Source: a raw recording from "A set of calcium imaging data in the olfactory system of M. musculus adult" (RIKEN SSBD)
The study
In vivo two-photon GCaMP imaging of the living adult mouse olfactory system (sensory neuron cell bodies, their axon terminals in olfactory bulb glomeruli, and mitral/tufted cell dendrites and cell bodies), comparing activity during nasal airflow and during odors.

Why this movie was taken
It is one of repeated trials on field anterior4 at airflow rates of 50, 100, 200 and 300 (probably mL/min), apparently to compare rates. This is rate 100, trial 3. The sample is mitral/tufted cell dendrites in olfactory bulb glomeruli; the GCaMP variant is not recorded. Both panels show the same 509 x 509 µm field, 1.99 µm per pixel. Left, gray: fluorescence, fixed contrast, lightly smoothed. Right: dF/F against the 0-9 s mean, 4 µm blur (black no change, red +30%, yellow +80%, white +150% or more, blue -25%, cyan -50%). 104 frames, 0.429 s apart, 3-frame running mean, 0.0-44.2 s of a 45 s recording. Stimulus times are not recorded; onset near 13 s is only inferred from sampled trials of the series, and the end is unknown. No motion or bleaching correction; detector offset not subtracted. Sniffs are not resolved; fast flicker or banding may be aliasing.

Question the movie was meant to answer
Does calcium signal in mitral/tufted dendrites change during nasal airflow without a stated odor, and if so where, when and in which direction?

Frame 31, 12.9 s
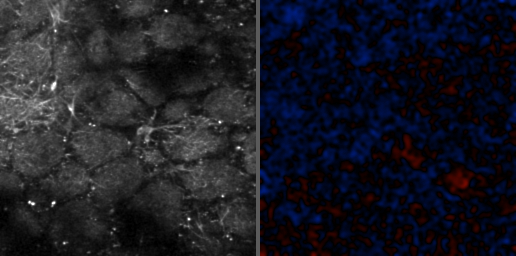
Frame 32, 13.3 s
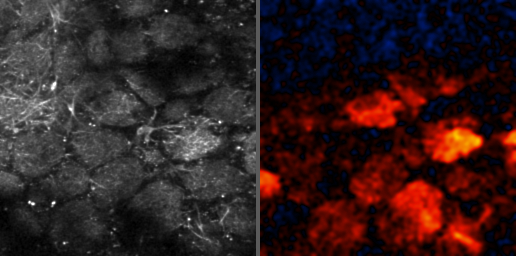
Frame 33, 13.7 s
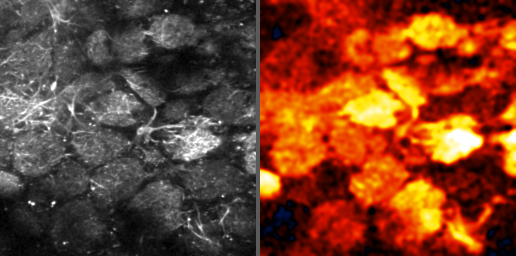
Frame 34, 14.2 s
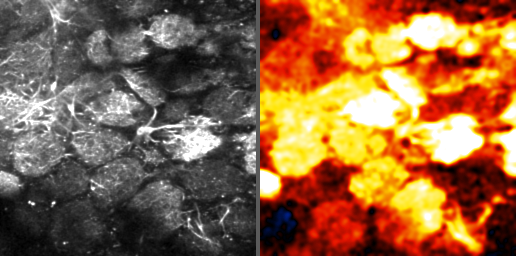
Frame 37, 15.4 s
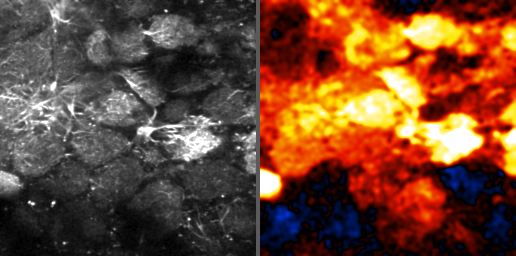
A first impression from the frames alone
A juxtaglomerular cell is active before and after the airflow response but is a dark hole at its peak. Frames: the body and its curving process brighten at 12.0-12.9 s. At 13.7-15.4 s a round spot within a few µm of the same place stays far below the strongly excited tissue around it. The body is then bright from about 18.9 s and peaks near 21.9 s, alone. The notes describe the early and late firing, but not the hole between them. Knowledge: periglomerular and other juxtaglomerular cells include types that are inhibited while their neighbours are driven. Inference: this one cell may be silenced or bypassed during the field-wide drive and released as the drive adapts. Because surrounding neuropil adds positive signal, its own calcium could even be below baseline at the peak. If confirmed, it would have the opposite timing to the tufts it touches.

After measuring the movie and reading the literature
One bulb cell stays quiet, then fires late
When air flows through the mouse's nose, one small cell in the olfactory bulb fails to brighten while the tissue touching it lights up, in all six repeats examined, and in four of the six it becomes unusually active several seconds later.

Three tests this claim most needs could not be run: airflow valve times, trials without airflow, and cell markers or spikes. A fourth, whether the cell falls below its own baseline, came out undecided. What remains is one cell in one field over six trials.

The boldest claim I keep is that a small body under a branching tufted cell is not driven by the airflow volley, in six of six trials. At 14.2-15.0 s it changes by -4 to +9%, while the tuft above it rises by at least 129-186% and the glomerulus below by 62-114%. The dark spot and the late-firing body coincide within about 2 pixels (4 µm), and the body is bright at baseline, so it is not a vessel or a gap.

It then becomes active late on average: +24% at 18-22.7 s, and +17% in the five siblings alone (circular shift, p about 1e-4 and 3e-4). Trial by trial, four of six exceed their own spontaneous peaks; one is a near tie at 24.9 s and one fails.

Two parts of the reader's account fail. Brightening before onset is within ordinary flicker (six-trial mean +0.4%). The cell is not alone: a second body at (180,166) is near baseline at the peak in four of six trials and late in six of six. Two bodies do not make a class.

Inhibition is untested. Uncorrected, the signal does not fall (+1%). Subtracting surrounding light makes it negative in every trial at coefficients of 0.65 or more, but not significantly at 0.4, and the main movie never leaves its spontaneous range. Inert dots do not fix the coefficient, and about a tenth of bright puncta in active tissue are also flat. I put true inhibition at 0.5.

Could processing have made this? The 3-frame mean blurs onset by under a second, so it could hide a brief dip or spike but not create a rise 3 s or more later. dF/F is not the cause, since linearised gray values show the same. Core pixels are unclipped at the peak; drift is small. Light from other depths could mask a fall, and the trials sit at slightly different depths.

The nearest paper opened, PMC3578271, describes odor-inhibited, tonically active juxtaglomerular cells, four of seven of which rebound. PMC6597857 shows superficial tufted cells suppressed by clean air. What is left as new is small: airflow without a stated odor, followed seconds later by activity in one cell. The likely source paper and a 2017 airflow paper could not be read, so absence from print is not established.

Airflow of several logged durations would decide: rebound or off firing should move with stimulus end.

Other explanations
1. Bypassed, not inhibited: the cell has no airflow drive and its late activity comes by a slow or state-related route (breathing, arousal). For: flat uncorrected trace, late timing spread 18.9-27.5 s, a second late body. Against: negative values after strong correction. About 0.4.
2. Off response to the end of airflow. For: late firing follows collapse of the tuft signal. Against: it comes about 3-10 s after the collapse and varies. Stimulus end is not recorded, so untestable; overlaps with rebound. About 0.2.
3. Hole and body are different structures (vessel, unlabelled cell). Against: same place within 2 px, bright at baseline, in two slightly different focal depths. About 0.04.
4. Processing or acquisition artefact (3-frame mean, dF/F, clipping, motion). See full report. About 0.03.
5. Autofluorescent object: explains the flat peak, not the flicker or late rise. About 0.02.

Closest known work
Nearest: PMC3578271 (opened; mouse juxtaglomerular neurons in vivo). 12% of odor-responding cells were INHIBITED, all seven recorded were continuously active, 4 of 7 rebounded above baseline at odor end; 3% had OFF responses. Same: a small juxtaglomerular-position cell with ongoing activity, not excited while neighbours are, later increase. Different: odor of known timing, bulk dye, spikes recorded. Left as new: airflow without a stated odor as the trigger and a late rise seconds after the tuft signal has collapsed, in one cell.
PMC6597857 (opened): 21 of 231 superficial tufted cells were suppressed by inhalation, including an example that responded the same in clean air as in odor. So suppression by air alone is known. Different: inhalation time scale; passages read do not describe a seconds-late rise.
PMC6620393 (opened): vasopressin superficial tufted cells in rat slices are mainly inhibited by olfactory nerve input; some rebound after current steps. Different: slice, identified type.
PMC13379368 (opened): excitatory and inhibitory periglomerular odor responses in awake mice. Different: odor, interneurons.
PMC12506969 (opened): airflow sensing and bulb inhibition; no such cell in the passages read.
PMC6596515 (airflow responses, J Neurosci 2017): tried, not in the open collection, unread; it may already contain this.

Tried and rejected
- Hole as a separate structure: rejected by registration in six trials.
- Clipping at the peak and motion: rejected. A few core pixels clip late in 100_1 (5%) and 50_4 (1%), which can only understate the late rise.
- Pre-onset firing: rejected.
- Fall below baseline without correction: not supported; with correction it depends on the coefficient. The inert-dot control is weak (13 dots, selected for a small rise) and cannot fix the coefficient.
- Wider comparison: of 445 bright puncta in active surroundings, 10% also rose by 5% or less, so a flat bright object is not rare in itself; this body differs by its flicker and late rise.
- Body-tuft anticorrelation outside the response: mixed.
- First per-trial late test returned NaN from an indexing error; replaced in checks.
- Left-edge body (9,175): strongly driven and decaying, not silent-then-late. Sites near (87,165) and (225,40): mostly driven at the peak.
- Cannot be run here: unaveraged frames, valve times, no-airflow trials, cell markers, spikes.

